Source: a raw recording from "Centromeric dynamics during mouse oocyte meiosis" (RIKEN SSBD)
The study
Confocal time-lapses of mouse oocytes in meiosis, concerned with SUMO, PIAS ligases, Sgo2 and PP2A at centromeres, and with centromeric cohesion.

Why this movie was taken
It is one of several recordings of oocytes expressing mNeonGreen-PIAS(dn)-Rec8f-CENP-C, a dominant-negative PIAS tethered to kinetochores through what is, by its name, a cleavable Rec8 fragment. A companion set uses a non-cleavable version, Rec8f(nc). Left panel: fluorescence, with the fusion in green and H2B-mCherry (chromosomes) in magenta, as a maximum projection of 10 planes 2.6 µm apart, so depth is lost. Right panel: transmitted light, middle plane only. 147 frames, about 6.02 min apart, 0 to 879 min; 0.119 µm per pixel, 30 µm field. The meiotic stage at the first frame is not recorded. Whole-field jumps are probably the microscope re-centring. Images are smoothed, gamma 0.8, with one fixed contrast per channel, so a weak channel can show mostly background; bleaching is uncorrected. One frame is missing and black. The last usable frame shows no clear sample in either panel. Nobody chose this recording for what it shows; it may be uneventful.

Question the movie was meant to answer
With this cleavable fusion, where is the green signal over time, and how do the chromosomes behave?

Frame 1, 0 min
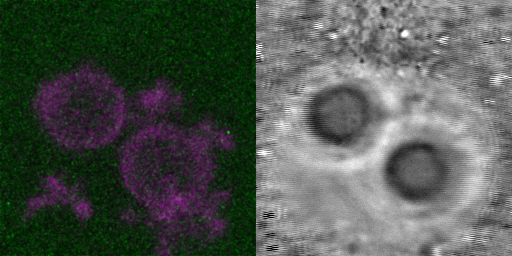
This is a fully grown mouse oocyte still in prophase I arrest, with its large nucleus, the germinal vesicle, intact. Smooth nucleoplasm fills most of the transmitted-light field, bordered by granular cytoplasm, and holds two dense spherical nucleoli. H2B-mCherry chromatin wraps both nucleoli as shells, and the rest lies in irregular clumps nearby. This resembles the surrounded-nucleolus state, which in other work marks transcriptionally quiet oocytes competent to resume meiosis. No individual bivalents can be resolved.

Normally, CDK1 activation breaks down the envelope, bivalents condense and a spindle aligns them. At anaphase I, separase cleaves Rec8 cohesin along the arms, while Sgo2-PP2A protects centromeric Rec8, so sister chromatids stay paired until meiosis II.

The fusion should use CENP-C to hold dominant-negative PIAS at kinetochores, where it would interfere with local SUMO ligase activity. If the Rec8 fragment works as a separase-sensitive linker, cutting it at anaphase I should free the PIAS part; since mNeonGreen appears to sit on that side, the kinetochore signal would then fall.

For now, mNeonGreen shows no convincing centromeric foci above noise. Its faint haze is weaker over the nucleus than over the surrounding cytoplasm, as if fusion already made is kept outside the envelope. Cytoplasmic autofluorescence could give the same pattern, so this is only suggestive.

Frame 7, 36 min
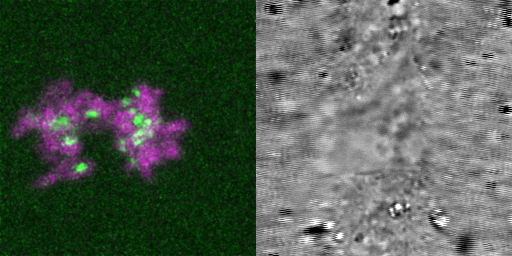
The oocyte has resumed meiosis: its nucleoli dissolve, and the germinal vesicle breaks down between 18 and 24 min. One nucleolus turns pale by 12 min, and by 18 min both chromatin shells have shrunk and brightened. Up to 18 min the mNeonGreen haze stays weaker over the nucleus; by 24 min it is as strong there as in the cytoplasm, although granules still keep out. Soluble protein has therefore probably entered through an opened envelope. The smooth zone loses its sharp outline but persists around the chromosomes. CDK1 activity probably drives both nucleolar disassembly and chromosome condensation. Having lost their spherical supports, the shells collapse into two irregular masses joined by chromatin, with projecting arms by 36 min. Individual bivalents remain unresolved, and there is no sign of alignment.

The fusion now marks chromosomes in foci, faint at 24 min and strong by 36 min, consistent with CENP-C targeting to centromeres. The larger foci probably contain several clustered centromeres. Appearing just as the haze fills the nuclear space, the foci most simply reflect entry of fusion previously kept in the cytoplasm, although condensation, new translation or improved CENP-C binding could contribute. The linker is evidently still holding mNeonGreen there.

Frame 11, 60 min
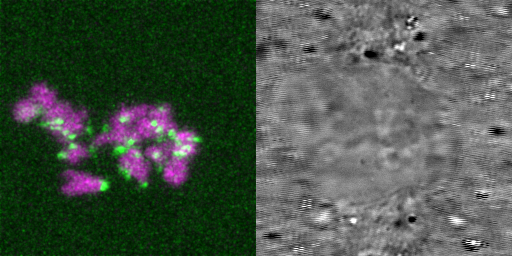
The oocyte is now in early prometaphase I: its chromosomes keep compacting and start to come apart as individual bodies. The ragged chromatin masses break into thicker, smoother lobes, and the link between the two groups thins until they look almost separate at 60 min. One outlying body has its arms splayed from a single mNeonGreen-marked end at 42-48 min, then closes into a wedge about 5 µm long by 60 min. Mouse centromeres lie at chromosome ends, so this fits end-on centromeres, but overlap in projection leaves unclear whether it is one bivalent.

The fusion resolves from a few large patches into many smaller foci, increasingly at chromatin edges. Centromeres probably are declustering, perhaps aided by early microtubule forces, though no spindle or alignment is visible. Foci remain strong, so the linker appears intact. A smooth, granule-poor zone still surrounds the chromosomes.

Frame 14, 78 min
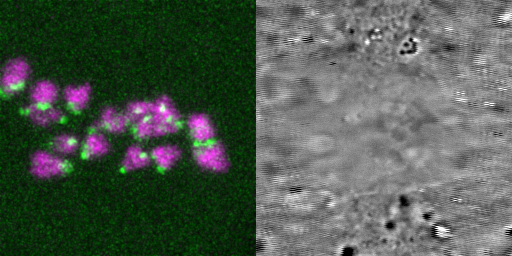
The bivalents are now separating from one another as prometaphase I continues. The two chromatin masses open mainly between 66 and 72 min, and by 78 min about ten compact lobes, most about 3 µm across, stand apart, with one cluster still unresolved. The group also stretches from about 22 µm to at least 27 µm, reaching the field edge. Condensation alone would not spread chromosomes this way, so microtubules newly growing among them are probably pushing or carrying them apart. In other mouse oocytes, this leads to a belt around the forming spindle. No spindle or plate is evident here, although the granule-poor zone persists.

The fusion stays bright at chromosome ends and junctions. One small body near the cluster carries two separate foci, as expected for a bivalent's homologous centromeres. Elsewhere, two lobes share a row of foci, probably different bivalents whose centromeres remain clustered, though one bivalent is possible. The linker still appears intact.

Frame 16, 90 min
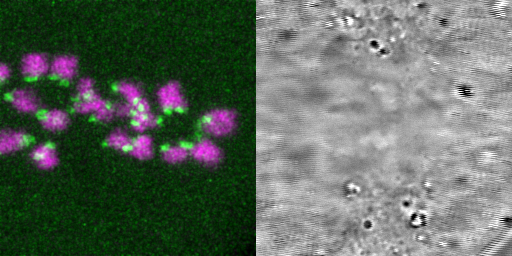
The oocyte is sorting its bivalents into a looser prometaphase array, with many centromeres turned inward. Loose upper and lower rows of bodies now lie above and below a still-tangled centre, and most outer bodies carry their mNeonGreen foci on the side facing the middle. Two lower bodies had foci on their outer edges at 78 min but not at 90 min. In other mouse oocytes, the prometaphase belt has centromeres toward the spindle and arms outward, so microtubules among the chromosomes are probably gripping kinetochores while pushing arms away. Projection hides depth, and no spindle is visible.

The central cluster sheds one body, which carries two adjacent foci, as expected for a bivalent not yet stretched between poles. The two lobes that shared a row of foci resolve into three bodies with largely separate foci, favouring clustered centromeres of different bivalents. About thirteen bodies now stand apart, some leaving the field, so total spread is unmeasurable. Strong foci show that the fusion remains at kinetochores.

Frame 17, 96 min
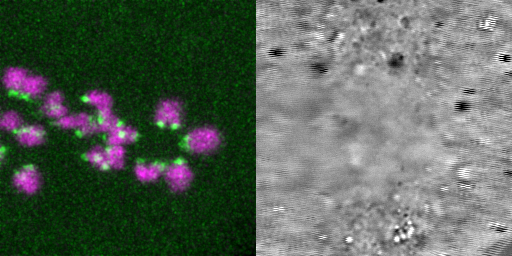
The oocyte is still in prometaphase I and is rearranging its bivalents individually, without a plate. After discounting a shift shared by the whole group, which is not chromosome movement, one upper body has moved about 2 µm away from the central cluster, its two mNeonGreen foci still facing inward. With the outermost body and two lower ones, it now lines a chromatin-free space toward which their centromeres point. This strengthens the belt reading: microtubules in that space probably hold kinetochores while pushing arms outward, though no spindle is visible.

The central tangle loosens on one side, where an upright body and a more horizontal one become easier to distinguish; the rest remains linked or overlapping. Nearby, a body whose foci clustered at one end now carries them along its upper side, suggesting rotation or centromere separation. The paired upper bodies instead draw together, so spreading is not uniform. Bright foci show no general loss of fusion from kinetochores, consistent with an uncut linker.

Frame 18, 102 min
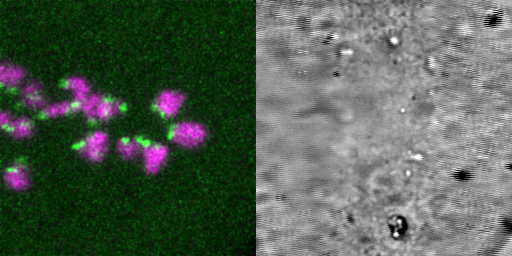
The oocyte continues prometaphase I, its bivalents turning and shifting individually around the chromatin-free space. Allowing for a common drift, the right end of the central cluster moves away from the lower bodies, opening the gap beneath it by about 2 µm. The upper body turns roughly 45° as it shifts about 1.5 µm, so its two foci still point toward the space. Keeping centromeres inward during a turn suggests that microtubules hold kinetochores there, supporting the belt reading, although no spindle is visible.

The foci also protrude more from chromatin: one lower body has a focus pair projecting from its side, and its wedge-shaped neighbour carries bright foci at the inner corner. Microtubules are probably pulling these centromeres, but rotation could expose them in projection. The first body looked double at 96 min and is now compact, perhaps because two bivalents overlap.

The fusion remains bright at kinetochores, with no sign of linker cleavage. There is still no metaphase plate.

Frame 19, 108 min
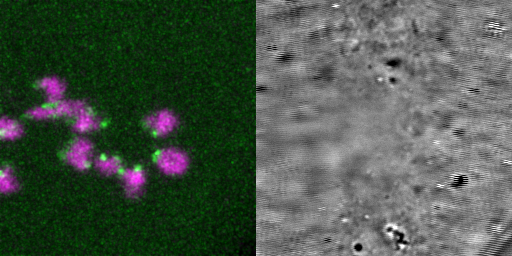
The oocyte remains in prometaphase I, and some centromere pairs are now separating, as expected if microtubules are starting to pull homologous kinetochores apart. The wedge-shaped lower body had two foci about 1 µm apart at 102 min; they now sit about 2 µm apart across its inner end. On the body left of the small one, a projecting pair gives way to a faint focus at one side and another on the opposite lower edge. That could be a bivalent beginning to bi-orient, but rotation or overlapping foci could look the same. The outermost body keeps its foci paired, so any stretching is not synchronous.

Beyond a common drift, the side of the array nearest the cortex swings about 3 µm further than the opposite side, suggesting that the chromosomes turn partly as a linked group, through shared microtubules or because the whole oocyte rolls. The chromatin-free space persists, with many foci still facing it; no plate or spindle is visible. Some foci dim while neighbours stay bright, which fits changing depth better than linker cleavage.

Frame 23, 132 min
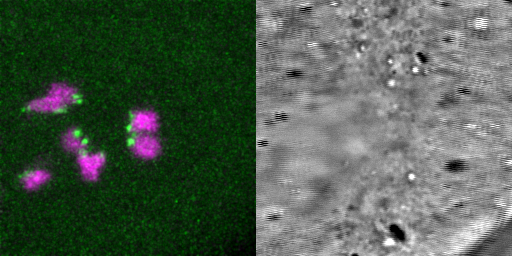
The oocyte is still in prometaphase I, and its bivalents are joining local rows with centromeres turned toward the chromatin-free space. The two bodies at the edge nearest the cortex close from about 5 to 3 µm apart by 120 min, then stay together, and their foci line up along their shared inner side. Microtubules in the space are probably drawing these kinetochores into a common belt, though no spindle or plate is visible.

The body beside the small one keeps foci at opposite ends through 120 min, supporting possible bi-orientation. It then swings away from its neighbour and its foci dim, so that attachment is not confirmed as stable. The wedge's foci remain about 2 µm apart without stretching further.

One upper body fades by 120 min and others leave the field, so fewer visible bodies do not mean congression. The cortex shifts roughly with the chromosomes, arguing against spindle migration. Bright foci elsewhere show no general fusion release.

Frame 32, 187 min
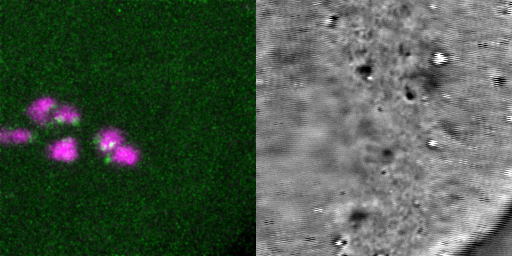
The oocyte is still in prometaphase I, and it appears to be stretching one of its bivalents between opposite ends. This body forms a thin rod about 5 µm long from 163 min, and at 175-181 min it carries a mNeonGreen focus at each end and almost no signal between. Foci at both ends of a thinned bivalent are what bi-orientation under tension should give, although neighbouring chromatin near one end leaves some doubt about which body owns that focus.

The visible bivalents also draw into a tighter group, though not a metaphase plate. The upper body and former wedge close from about 9 to 5 µm apart, mostly between 144 and 181 min, and the chromatin-free space narrows. Microtubules probably are gathering the belt around a developing spindle, but the array turning in projection could look similar; bodies beyond the field also prevent a count of aligned bivalents.

The pair nearest the cortex reopens to about 4.5 µm at 138-144 min, closes again by 151 min, then swings from upright to oblique, so neighbouring bivalents are not yet held at fixed spacing.

Many foci now overlie chromatin and look dimmer than at 132 min. Rotation, depth or bleaching could explain this; without anaphase, separase cutting the linker is unlikely. Fusion remains at several kinetochores.

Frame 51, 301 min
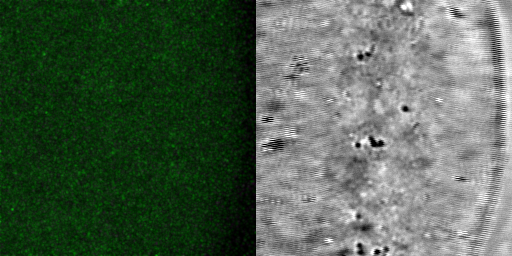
The oocyte is still in prometaphase I when its chromosomes slip out of view between 241 and 259 min, with kinetochores gripped but no plate. The tightening noted at 187 min does not last. The cortical pair moves from about 5.5 to 9 µm from the nearest lower body by 223 min, its members part from under 3 to about 4 µm, and foci occupy the gap between them. The nearer member then returns to about 5 µm from that lower body by 235 min, while its partner, now 5.6 µm away, is no longer visible at 241 min. Microtubules probably are pulling these centromeres toward the space while arms trail outward, without yet holding each bivalent in place.

One upper body arches at 205-211 min with foci near both ends, about 4 µm apart, and its neighbour has foci above and below at 223 min. Both fit bivalents under tension, but touching bodies make focus ownership uncertain.

The brightest foci lose about a third of their signal between 199 and 247 min while H2B stays bright; depth or bleaching could cause this, and no anaphase is seen. A clear focus is last visible at 247 min and H2B at 259 min, as bodies mostly slide out past the field edge. Cytoplasmic granules then drift about 13 µm the same way by 295 min, so the oocyte or the imaged area is being displaced. The disappearance is not linker cleavage, and spindle migration and anaphase cannot be judged.

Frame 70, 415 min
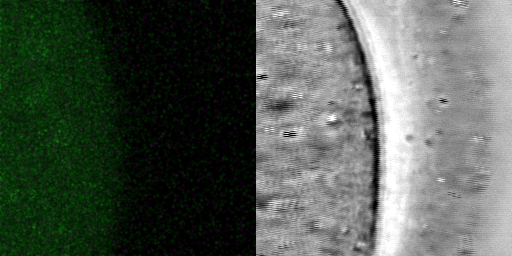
The oocyte cannot be staged over this interval, because its chromosomes stay outside the imaged volume and neither H2B-mCherry nor centromeric fusion foci return. The oocyte's edge moves about 14 µm inward across the field, while a granule in the surrounding coat stays roughly 11 µm from the oocyte surface from 373 to 415 min. Surface and coat moving together favour displacement of the whole cell or the microscope's tracking over shrinkage, supporting the earlier explanation for the lost chromosomes.

A diffuse mNeonGreen-channel haze fills the cytoplasm and drops at the oocyte's edge, so it is cell-associated: soluble fusion, autofluorescence or both. It cannot be read as fusion released from kinetochores, since a similar haze was already in the cytoplasm before envelope breakdown.

The visible surface stays smooth, with no polar body. In other mouse oocytes, metaphase I is reached about 6 h after envelope breakdown [PMC12436617], roughly the time reached here, but alignment, anaphase and linker cleavage remain untested.

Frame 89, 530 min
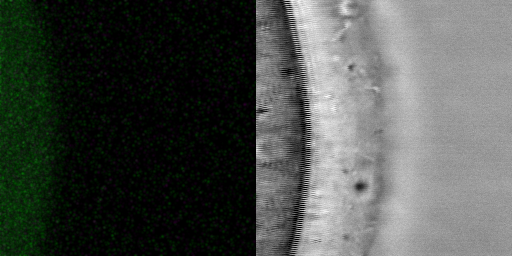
The oocyte and its coat are being carried out of the field together, so meiosis still cannot be staged. The drift is not steady: between 421 and 439 min the oocyte surface comes back by about 5 µm, and the pale layer around it, probably the zona pellucida plus any perivitelline space, changes from about 13 to 9 µm wide. Such a joint change would follow if the imaged plane now cuts the oocyte at a different depth, so it need not mean that the coat thinned. From 439 min the surface withdraws again, 9 µm of it between 452 and 530 min and fastest after 494 min, and the coat's outer boundary keeps pace about 9 µm away. A shrinking oocyte should widen that gap, so this strengthens the displacement reading.

The mNeonGreen-channel haze still ends at the oocyte surface and is absent from the coat. H2B and convincing centromeric foci do not return, so this says nothing about linker cleavage.

The oocyte is roughly 8.5 h past envelope breakdown, when many mouse oocytes have extruded or are extruding a polar body. None appears along this smooth arc, but extrusion could have happened elsewhere.

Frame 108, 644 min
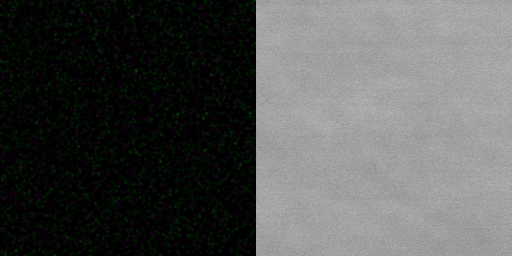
The oocyte leaves the field completely, so its meiosis can no longer be followed. Its surface and the coat's outer boundary both shift about 5.5 µm between 530 and 548 min, as does a dark granule within the coat, and the gap between surface and boundary stays near 9 µm. Oocyte and coat therefore move as one rigid body, which means displacement of the cell or the imaged area rather than shrinkage, lysis or polar body extrusion. The oocyte is gone by 566 min and only the coat's outer halo remains at 590 min. From 608 to 644 min there is only medium.

The mNeonGreen-channel haze leaves with the oocyte, confirming that it belongs to the cell. Its loss is not linker cleavage. Isolated specks persist without any cell, so they are detector noise, supporting the early caution about calling them centromeres.

About 10.4 h after envelope breakdown, anaphase I could have occurred, failed or been delayed; this recording cannot distinguish these outcomes.

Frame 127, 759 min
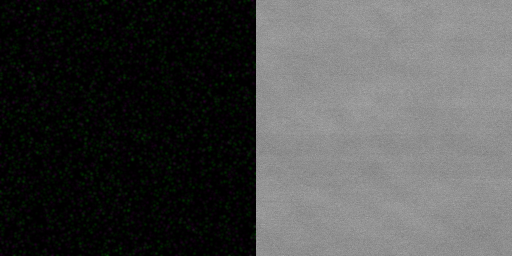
The oocyte stays outside the imaged volume from 644 to 759 min, so this interval carries no information about its meiosis. Neither cytoplasm nor coat returns in transmitted light, and no H2B-mCherry chromatin or cytoplasmic mNeonGreen haze reappears. The remaining specks are scattered over the whole field and do not persist as the same structures from one moment to the next, which fits the detector-noise reading and not fusion shed into the medium.

By about 12 h after envelope breakdown, many mouse oocytes in other work have finished meiosis I and are held at metaphase II [PMC12436617]. Whether this one did so is unknown: its chromosomes were last seen at 259 min, and fusion was still clear at a kinetochore at 247 min, in prometaphase I. The lack of signal now is therefore evidence neither for linker cleavage nor for a meiotic arrest caused by the tethered PIAS fragment.

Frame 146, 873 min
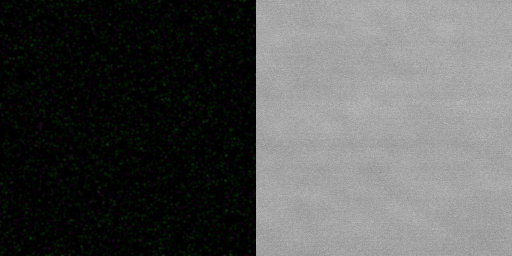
The oocyte never returns to the imaged volume, so its meiosis stays unobserved to 873 min, about 14 h after envelope breakdown. No cytoplasm, coat or H2B-mCherry chromatin reappears. A brighter pair of mNeonGreen-channel specks at 837 min is gone by 855 min, so it is noise, not centromeres or shed fusion.

The recording therefore answers only the first part of its question. The fusion appeared on chromosomes around envelope breakdown, resolved into foci at bivalent ends, and was still clear at a kinetochore at 247 min, shortly before the last chromosome left view. Its bivalents condensed, separated and probably formed a loose prometaphase belt with centromeres inward, and at least one was drawn into a rod with foci at both ends, but no plate was seen. Those hours precede the usual time of anaphase I, about 8 h after envelope breakdown [PMC12436617], so persistent foci are what an uncut linker predicts, yet they do not show that separase can cut it. Whether tethered PIAS(dn) alters centromeric cohesion or chromosome segregation remains untested in this oocyte.

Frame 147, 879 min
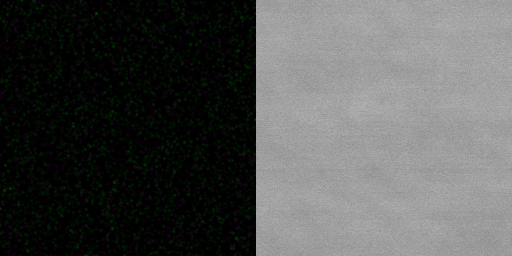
The oocyte is still outside the imaged volume at 879 min, so this last interval adds nothing about its meiosis. No cytoplasm or coat appears in transmitted light, and the faint specks in both fluorescence channels rearrange completely within one 6 min step, as detector noise would; neither H2B-mCherry chromatin nor kinetochore-bound fusion can be recognised among them.

The conclusion at 873 min therefore stands. The fusion was last clearly seen on a prometaphase I kinetochore at 247 min, before separase would normally be active, and the empty field afterwards cannot be counted as fusion release. Judging whether the Rec8 linker is cut, and whether the tethered PIAS(dn) disturbs centromeric cohesion, would need an oocyte kept in view through anaphase I, ideally compared with the non-cleavable Rec8f(nc) version.

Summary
This oocyte began in prophase I arrest, its chromatin wrapping two nucleoli (0 min). Probably driven by CDK1, it dissolved the nucleoli from 12 min and broke down its envelope between 18 and 24 min, when the mNeonGreen haze, until then weaker over the nucleus, became even across it. The chromatin shells collapsed into two masses, and the fusion appeared on them, faint at 24 min and strong by 36 min, as expected if CENP-C carries it to centromeres. Compacting bivalents came apart mainly at 66-78 min. By 90 min many centromeres faced inward and arms outward, resembling the prometaphase belt known from other mouse oocytes, in which chromosomes gather toward the rim of the future spindle equator [PMC12457643]. No spindle was visible here. Bivalents kept turning and regrouping without forming a plate, and at least one was drawn into a rod with foci at both ends (175-181 min), as bi-orientation under tension should give. A clear fusion focus was last seen at 247 min and chromosomes at 259 min, as they slipped out of the imaged volume; the oocyte left the field by 566 min. In other work, separase cuts Rec8 at anaphase I, about 8 h after envelope breakdown, whereas Sgo2-PP2A protects centromeric Rec8 [PMC12436617]; neither step was observed.

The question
The movie answers this partly. The fusion shows no convincing foci in prophase (0 min), marks chromosomes from 24 min, and sits as discrete foci at bivalent ends and inner sides at 90 and 132 min. Foci look dimmer after about 187 min, which depth, rotation or bleaching could explain, but one is still clear at 247 min. Chromosomes condense, separate and probably form a loose belt, without a plate. Persistent foci before anaphase fit an uncut linker but do not show that it can be cut. Later frames (530 and 879 min) contain no chromosomes, so cleavage, segregation and any effect of tethered PIAS(dn) remain untested. A companion oocyte with the same fusion reached anaphase about 7 h after envelope breakdown, well after this one was lost.

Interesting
1. The fusion reaches centromeres only around envelope breakdown, just as the mNeonGreen haze fills the nuclear space. Two companion oocytes show the same sequence, so the envelope probably kept the fusion out. The timing is fairly sure and the cause moderately so: the haze may include autofluorescence, and CENP-C binding or new translation may also have risen. Tests: image untethered mNeonGreen-CENP-C and a nuclear-targeted fusion before breakdown, and block translation.

2. Centromeres of different bivalents probably stay clustered after the arms separate: lobes sharing a row of foci at 78 min resolve into three bodies by 90 min. Shared heterochromatin could hold them until microtubules pull. Confidence is moderate because projection overlaps bodies. Tests: unprojected stacks with a satellite-DNA marker, with and without nocodazole.

3. Neighbouring bivalents approach and part repeatedly: the cortical pair closes by 120 min, reopens by 138-144, closes by 151 and parts again from 217, to over 5 µm at 235. Unstable attachments could cause this, but rotation could mimic it, so confidence is low. Whether PIAS(dn) contributes is unknown. Tests: track kinetochores in 3D with a microtubule marker, comparing PIAS(dn) with fusions lacking it.

